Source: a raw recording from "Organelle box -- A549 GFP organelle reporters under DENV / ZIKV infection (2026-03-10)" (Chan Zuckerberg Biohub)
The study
Live A549 human lung adenocarcinoma cells, each well carrying one GFP-tagged organelle marker, were imaged in 3D every 6 h on a spinning-disk confocal in two uninfected wells, a Dengue virus well and a Zika virus well.

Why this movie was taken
It is one of 16 SLC3A2 fields from the Zika virus well (D4), part of a collection comparing organelle markers across infection conditions; it was not chosen for what it shows. Left: GFP-tagged SLC3A2, a plasma membrane marker, as a maximum projection that may not span the cells' whole depth (gamma 0.7, fixed contrast; the brightest parts can saturate). Right: label-free phase of the same field, one plane, reconstructed from brightfield. Scale 0.353 µm per pixel. There are only 4 frames, at 0, 6, 12 and 18 h after the first; filming began a few hours after virus was added, exact delay and dose not given. No channel reports which cells are infected. Cells can move, divide or detach unseen between frames. Bleaching, drift and focus are uncorrected. Fields of one well may overlap and are not independent replicates.

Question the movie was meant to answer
Do the plasma membrane marker, cell shape and cell number change over 18 h in a Zika virus-exposed well, and does any change differ from uninfected wells?

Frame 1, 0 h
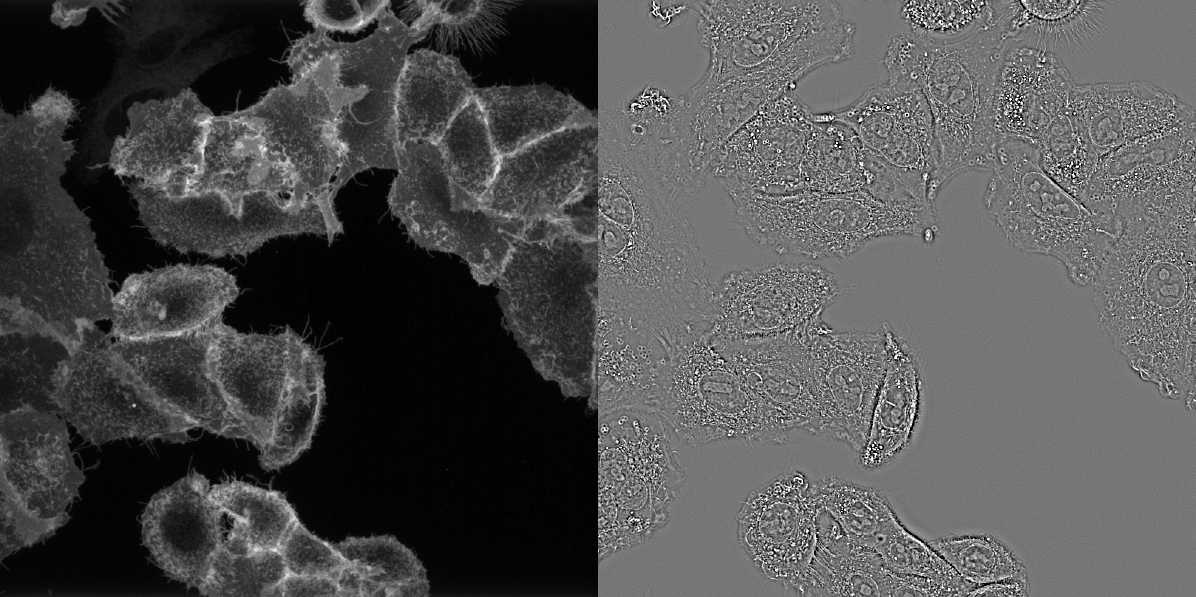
These A549 cells are lung adenocarcinoma epithelium growing as subconfluent islands, and the GFP tag follows SLC3A2 (CD98 heavy chain). In other work, this glycoprotein carries amino acid transporters such as LAT1 and xCT to the cell surface and also associates with integrins, linking nutrient uptake to adhesion [PMC10562705]. Zika virus enters by endocytosis and replicates on remodelled ER, so any surface change would probably be indirect, through altered synthesis, trafficking, adhesion or cell death.

At this first time point most cells look well spread and attached. SLC3A2 outlines their surfaces, including short microvillus-like projections and finer filopodia or retraction fibres at free edges. It is strongest along many cell-cell borders, where two membranes lie side by side and stand up through the projected depth; one such border already joins the upper island to the right-hand one. Broad, sheet-like protrusions overlap neighbours in the upper island, suggesting active ruffling. Phase shows intact nuclei with nucleoli and granular cytoplasm. Marker level already varies: a spread area beside the upper island holds at least two nuclei but only a faint, diffuse signal that leaves the nuclei dark and outlines no microvilli, so dimness alone cannot indicate infection.

Two cells at the top of the field are rounded, one ringed by radiating fibres; they could be in mitosis or detaching. The dense granular clumps near the upper left carry strong SLC3A2 and microvilli, and one is plainly the tip of a spread cell, so they are probably ruffled cell margins, not dying cells. With virus already present for hours, this is not a pre-infection baseline.

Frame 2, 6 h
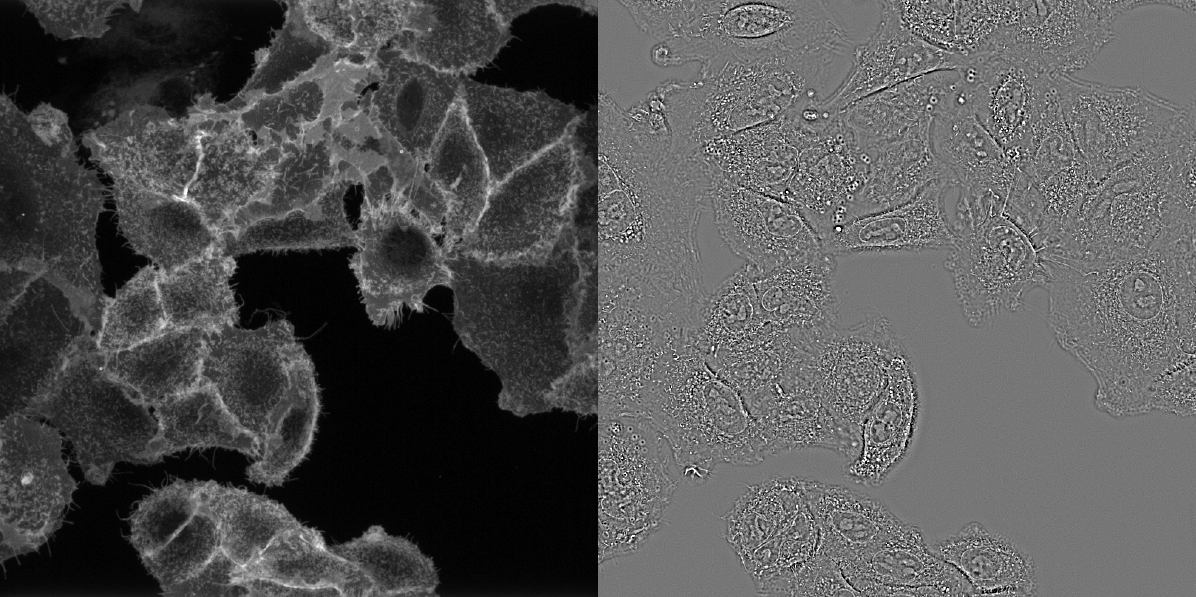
The islands are still growing and rearranging, with no sign of general surface loss or cell death. The single cell atop the middle island at 0 h is replaced by two small neighbours sharing a new SLC3A2-rich border, and a similar pair replaces the domed cell at the end of the lowest island. The broad lower cell of the upper island, with one nucleus at 0 h, has likewise given way to two nucleated cells, one of them narrow and stretched along the free edge, and a small triangular cell has appeared within the middle island. All four sites probably reflect divisions, though none was captured. The middle island now touches the upper one. The upper island's thin, overlapping sheets reach further over its existing contact with the right-hand island, consistent with actin-driven lamellipodia.

One cell at the right-hand island's free edge has become compact and fringed with fibres, with gaps opening toward its neighbours. Phase still shows its nucleus and nucleoli, so it looks like an interphase cell pulling in its margin rather than mitotic rounding. Spread cells now occupy the top of the field where the rounded ones stood, so those may have respread. The barely labelled cells remain attached, though one has thickened into a lens-shaped body around its nucleus. Nothing here distinguishes a Zika effect from ordinary growth and motility.

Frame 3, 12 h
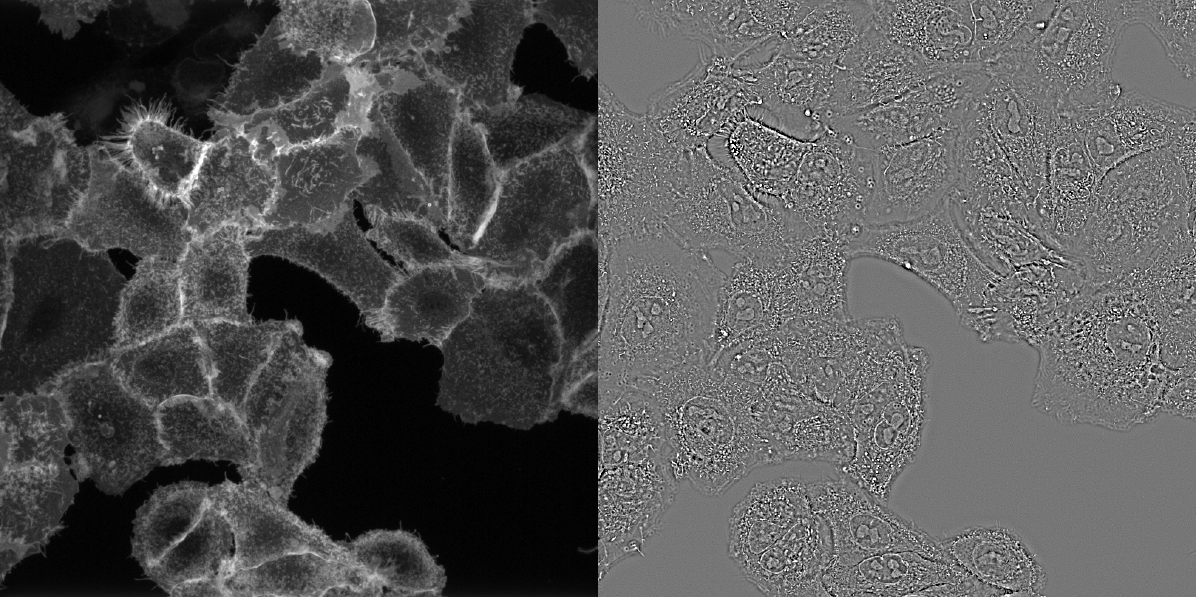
The islands are closing into a more continuous epithelium, with cells still probably dividing and no general loss of surface SLC3A2. The compact cell at the right-hand island's edge is replaced by two smaller neighbours joined along a fibre-rich border. It probably divided, so its earlier contraction may have preceded mitosis, although migration of a neighbour into that place remains possible. The narrow lower cell of the upper island has spread toward this pair, leaving a smooth concave margin consistent with tension in an actin arc.

The upper island's overlapping sheets have partly resolved into distinct SLC3A2-rich borders, probably as ruffling gives way to firmer contacts. The middle island's small pair has enlarged, its crescent-shaped edge cell has flattened, and the lowest island now reaches it. In the barely labelled cells, now showing at least three nuclei, the faint signal includes thin rims around nuclei and still no microvilli. What tag they carry therefore seems largely intracellular, perhaps in the ER and nuclear envelope.

At the upper island's outer edge, beside these dim cells, one previously spread cell has drawn in, leaving radiating retraction fibres but keeping its bright border with its neighbour. That could be premitotic retraction, motility or early detachment; in other cells, mitotic entry weakens matrix adhesion while strengthening adhesion to neighbours [PMC10104879]. Infection cannot be assigned.

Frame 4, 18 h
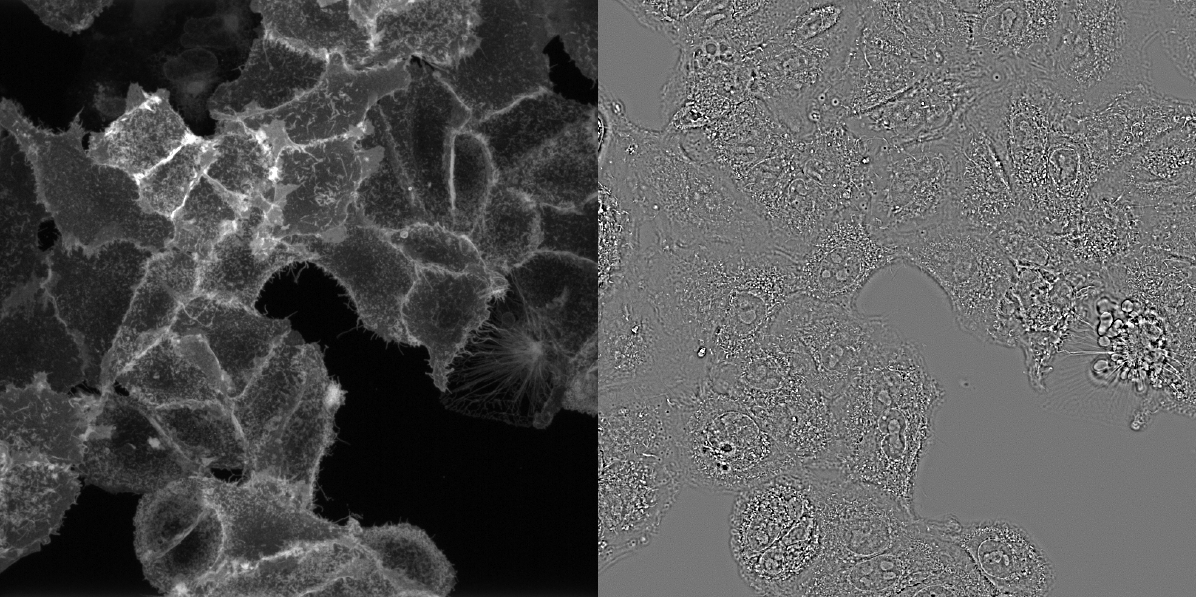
The epithelium is still gaining cells and closing its gaps, but one cell now appears to be dying. The broad, flat cell at the lower edge of the right-hand island, whose nucleus had looked intact at every earlier time point, has collapsed: phase shows a cluster of round blebs where it lay, and SLC3A2 marks a star of retraction fibres across its former footprint. Blebbing of this kind fits actomyosin-driven apoptosis better than smooth mitotic rounding. Zika could have caused it, but A549 cells can also die without virus, and one death cannot be assigned.

At the upper island's outer edge, the cell that had drawn in is replaced by two spread cells sharing a strong SLC3A2 border. It probably divided, favouring premitotic retraction over detachment. Its neighbour has probably divided too, since a new border crosses its place. The middle and lowest islands have joined more broadly.

A few attached cells also change inside. The pair at the end of the lowest island has become coarsely granular, and dark, vacuole-like bodies a few micrometres wide lie by the nucleus of the middle island's broad left-hand cell and in the dim cells. Zika infection can swell the ER into vacuoles [PMC6971992], but lysosomes or lipid droplets would look similar here. Surviving well-labelled cells keep SLC3A2 at their borders and microvilli, so there is no general surface loss; a Zika-specific effect needs the uninfected wells.

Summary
A549 cells grow as an epithelium by dividing, spreading and sealing borders with neighbours. SLC3A2 follows their surface, including microvilli, retraction fibres and paired membranes at contacts. At 0 h, hours after virus addition, the cells form well-attached islands, with broad, overlapping sheets in the upper one, which already touches the right-hand one. By 6 h, new cells or pairs appear at four sites in the upper, middle and lowest islands, probably after unseen divisions, and the upper island meets the middle one. By 12 h, a compact, fibre-fringed cell has given way to two neighbours, and the lowest island reaches the middle one. By 18 h, a cell that had drawn in at the upper island's outer edge is replaced by spread neighbours, and contacts have broadened. Growth and motility therefore dominate. The exception is a broad cell at the right-hand margin, which becomes a blebbed cluster between 12 and 18 h, probably by apoptosis. Most surviving cells remain spread and keep SLC3A2 at their surfaces.

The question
Partly. SLC3A2 stays on the surface and at borders: typical brightness of labelled areas ends about 4% below its start, against no change to a 17% rise in three uninfected fields from two wells and no change to a 9% rise in two other Zika fields. Bleaching, focus and projection depth limit this, but no large loss is seen. Individual cells change shape without a shared rounding response. Labelled cells cover about 55, 66, 72 and 74% of the field in turn. Uninfected fields rise from 30-45% to 54-76%, and the other Zika fields from 59-64% to 80-82%. The Zika fields start denser and slow as they fill, so the smaller relative gain is not evidence of a viral effect. Cell number appears to rise, judging by new borders and nuclei, but no full count was made. One death appears at 18 h. Another field of the Zika well shows similar collapsed, blebbed cells over fibres at 18 h; none was evident in the three uninfected fields, although one held a cell packed with round bodies that kept its surface label. This hints at a difference but cannot establish one with few fields, one Zika well, no infection reporter and no pre-infection baseline.

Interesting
1. The collapsed cell at 18 h leaves an SLC3A2-positive star of fibres, while its blebs, obvious in phase, are poorly represented in the marker. The blebs may lie above the projection, or membrane may be left behind in fibres. Apoptosis is likely; vacuolating, paraptosis-like death, described for Zika [PMC6971992], is a weaker alternative. Full z-stacks, frequent imaging, caspase and viral envelope staining would test this.

2. Cells that drew in with fibres at 6 and 12 h were each replaced by a pair by the next frame, and the 12 h cell kept its neighbour border. This fits work showing that mitotic cells weaken matrix adhesion but strengthen adhesion to neighbours [PMC10104879]. Confidence is moderate, since migration is possible; rounded cells with radiating fibres also occur in uninfected fields. Minute-scale imaging with histone and integrin markers would decide.

3. A group of very dim cells persists beside the upper island, with at least two nuclei at 0 h and three at 12 h. Their faint signal is diffuse at first and shows nuclear rims at 12 and 18 h, with a brighter patch beside nuclei at 18 h, and never outlines microvilli. It could reflect low expression, or tagged protein held in the ER and Golgi; autofluorescence and infection are alternatives. Staining total CD98, GFP and an ER marker, with viral antigen, would separate these.

